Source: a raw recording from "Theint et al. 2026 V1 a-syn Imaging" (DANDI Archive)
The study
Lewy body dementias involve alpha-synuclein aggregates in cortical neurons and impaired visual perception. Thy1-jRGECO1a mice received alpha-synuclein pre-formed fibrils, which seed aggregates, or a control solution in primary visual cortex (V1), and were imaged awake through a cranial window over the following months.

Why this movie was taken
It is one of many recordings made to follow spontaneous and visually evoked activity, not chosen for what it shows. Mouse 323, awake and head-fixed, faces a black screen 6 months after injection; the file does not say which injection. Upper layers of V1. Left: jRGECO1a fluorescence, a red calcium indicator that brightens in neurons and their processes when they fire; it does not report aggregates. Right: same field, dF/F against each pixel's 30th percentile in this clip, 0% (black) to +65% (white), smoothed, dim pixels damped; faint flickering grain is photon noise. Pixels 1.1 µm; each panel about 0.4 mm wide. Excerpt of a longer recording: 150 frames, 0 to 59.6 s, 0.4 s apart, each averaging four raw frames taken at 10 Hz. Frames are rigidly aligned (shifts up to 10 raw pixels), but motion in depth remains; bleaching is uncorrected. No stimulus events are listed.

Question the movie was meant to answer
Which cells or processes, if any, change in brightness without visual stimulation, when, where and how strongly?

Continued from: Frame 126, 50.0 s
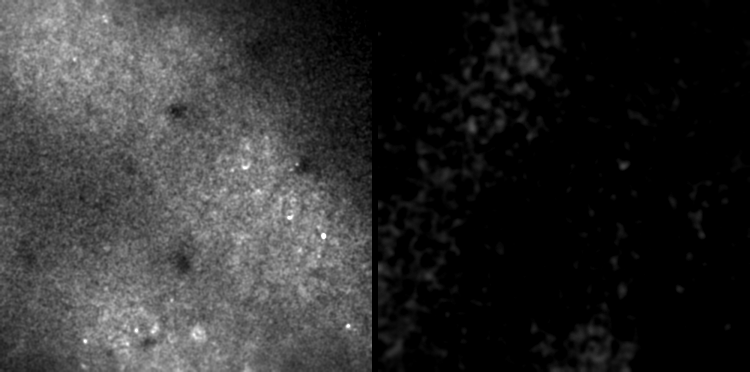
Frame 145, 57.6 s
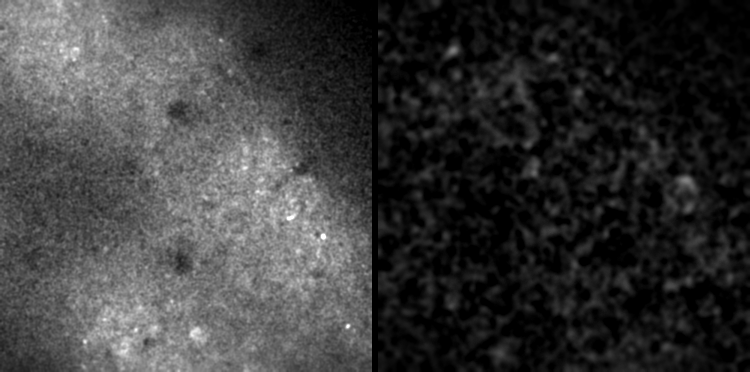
The network swings through another rise, trough and partial recovery, with a few elements active at each stage. By 51.2 s neuropil calcium has returned, mostly in the upper left, and by 52.4 s two compact upper-left sites and one in the lower left stand out, probably small somata. By 53.6 s nearly everything is slightly below baseline. This time the upper-left neuropil falls too, which weakens the idea of lasting regional drive there.

Activity is not stopped by the trough. A soma-sized site in the lower-left cluster flares strongly at 54.0 s, within one frame, and is weaker at 54.4 s, while neuropil is barely above baseline. One of the upper-left sites, first strong at 52.0 s, comes and goes until 55.6 s, so it probably fires in several bouts.

A strong site beside the mid-right vessel at 56.4 s is mostly gone by 56.8 s, the speed expected when jRGECO1a clears after a short burst. A lower-left ring is distinct in the 51.2 and 56.4 s rises and faint in the trough, which could be its own calcium or a small depth shift.

At 57.6 s activity is modest: an upper-left site and a curved mid-right patch roughly 25 µm across, which could be processes around a soma or displacement.

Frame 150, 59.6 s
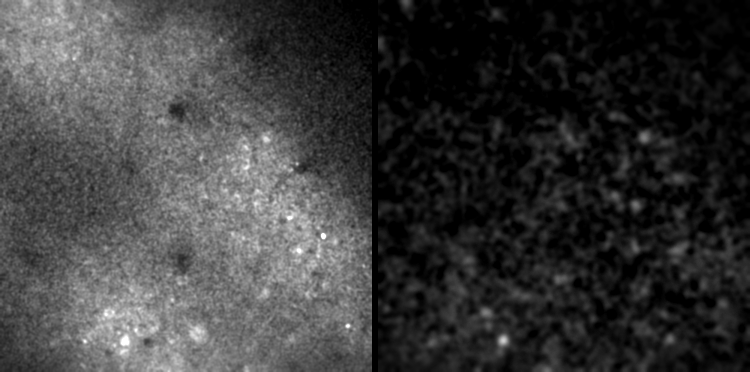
The network ends the clip with one more shared rise, after which activity shifts to the lower field. Neuropil calcium climbs nearly everywhere from 58.0 to 58.4 s, to about 12% above baseline. The compact site beside the mid-right vessel, which fired at 56.4 s, loads strongly again in both frames, weakens by more than half at 58.8 s and is gone by 59.2 s. That is the time course of a short burst followed by jRGECO1a clearance, and its return after 1.6 s marks a repeatedly active cell. The fine texture is briefly altered at 58.0 s, so some motion accompanies the start of the rise.

In the lower-left cluster, one site flares at 58.4 s. Two others follow at 59.2 s: the stronger, a ring-like profile and probably a small soma, weakens by 59.6 s as the other, about 35 µm away and also active at 54.0 s, becomes the brighter. One such exchange cannot show whether the two cells influence each other.

By then the upper-left neuropil is at baseline while lower tissue is modestly raised. That reversal further weakens the idea of lasting upper-left drive; shifting regional input or tissue tilt fits better. The curved 57.6 s patch lasted one frame, so it is doubtful as firing.

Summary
In this awake V1, excitatory neurons and their fine processes load with calcium when driven, and jRGECO1a reports it without a visual stimulus. Two kinds of activity overlapped. Neuropil calcium first flickered in single-frame swings of about 5-15%, including rises at 1.6, 6.8, 8.4, 9.6, 12.0, 21.6, 23.6 and 26.8 s. From 30.0 to about 46 s it then stayed raised, averaging 13% above baseline against 2% before and 4% after. This plateau peaked near 23% at 35.2 s (35% in the upper left), dipped at 34.0 and 39.6 s, and ended by 46.8 s. Flickering resumed, with a one-frame dip at 48.4 s and rises at 49.6 and 58.4 s.

Above this, compact elements about 10 µm across, probably small somata, were active for about 0.4-2.5 s. Because jRGECO1a halves in under 0.2 s in Thy1 lines (PMC6181368), the longer signals imply continued firing. Widely spaced cells were active together at 12.0, 30.0, 33.2 and 44.0 s, suggesting shared input. Several fired repeatedly: the cell midway between the central vessels (12.0, 14.8-16.0, 19.2 s), one beside the lower vessel (12.0, 24.4, 33.2 s), and one by the mid-right vessel (56.4, 58.0 s). Strong compact signals were more frequent during the plateau.

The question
Partly answered. Sparse, soma-sized cells brighten without visual stimulation, mainly mid-right, along the lower field and in the upper left; the strongest reach about +80 to +110%, beyond the +65% display limit. Neuropil changes are broader and weaker. The best evidence for firing is at 12.0-16.8 s, where the fine texture stayed steady and one cell reloaded after fading. The plateau is real in the recording, but its cause is open: texture changed at 30.8, 32.8, 34.4 and 35.2 s, so brain movement accompanied it. The upper left rose about twice as much as the right, so a uniform brightness change alone cannot explain it. The fast steps at 8.4-8.8 and 49.6-50.0 s show no detectable displacement, and the indicator is fast enough for them to be brief synchronous drive. Similar field-wide flicker occurs in another mouse and in this mouse at one month. Cell identity, spike counts and any effect of alpha-synuclein cannot be determined here.

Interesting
1. Eleven widely spaced profiles stood out in the same two periods, about 11-23 s and 37-46 s, and weakened together between and after them. The simplest reading is that the tissue sat at a slightly different depth then, so part of their apparent recurrence is exposure rather than firing. Moderate confidence; only the second period had raised neuropil, so this displacement does not by itself create the plateau. Volumetric imaging or a calcium-independent fluorophore would settle it.

2. The 16 s neuropil plateau could be an arousal or running bout, an uneven depth or tilt change, or both. Low confidence in the cause: in darkness excitatory V1 neurons were found largely unresponsive to running (PMC5030095), although a black screen is not full darkness. Pupil and running records would test it.

3. Many active profiles are rings, such as the lower-left cell (1.2 and 17.6 s) and two lower-edge cells about 30 µm apart (33.2-34.8 and 43.2-44.8 s), and sites match the size of the clear ring-shaped somata seen in this mouse at one month. Moderate confidence for somata, low for cell type. Apparent exchanges between neighbours 25-45 µm apart are no more common than chance: their signals are uncorrelated, like those of distant pairs. Immunostaining for neuronal markers and phosphorylated alpha-synuclein could show whether any carry aggregates.

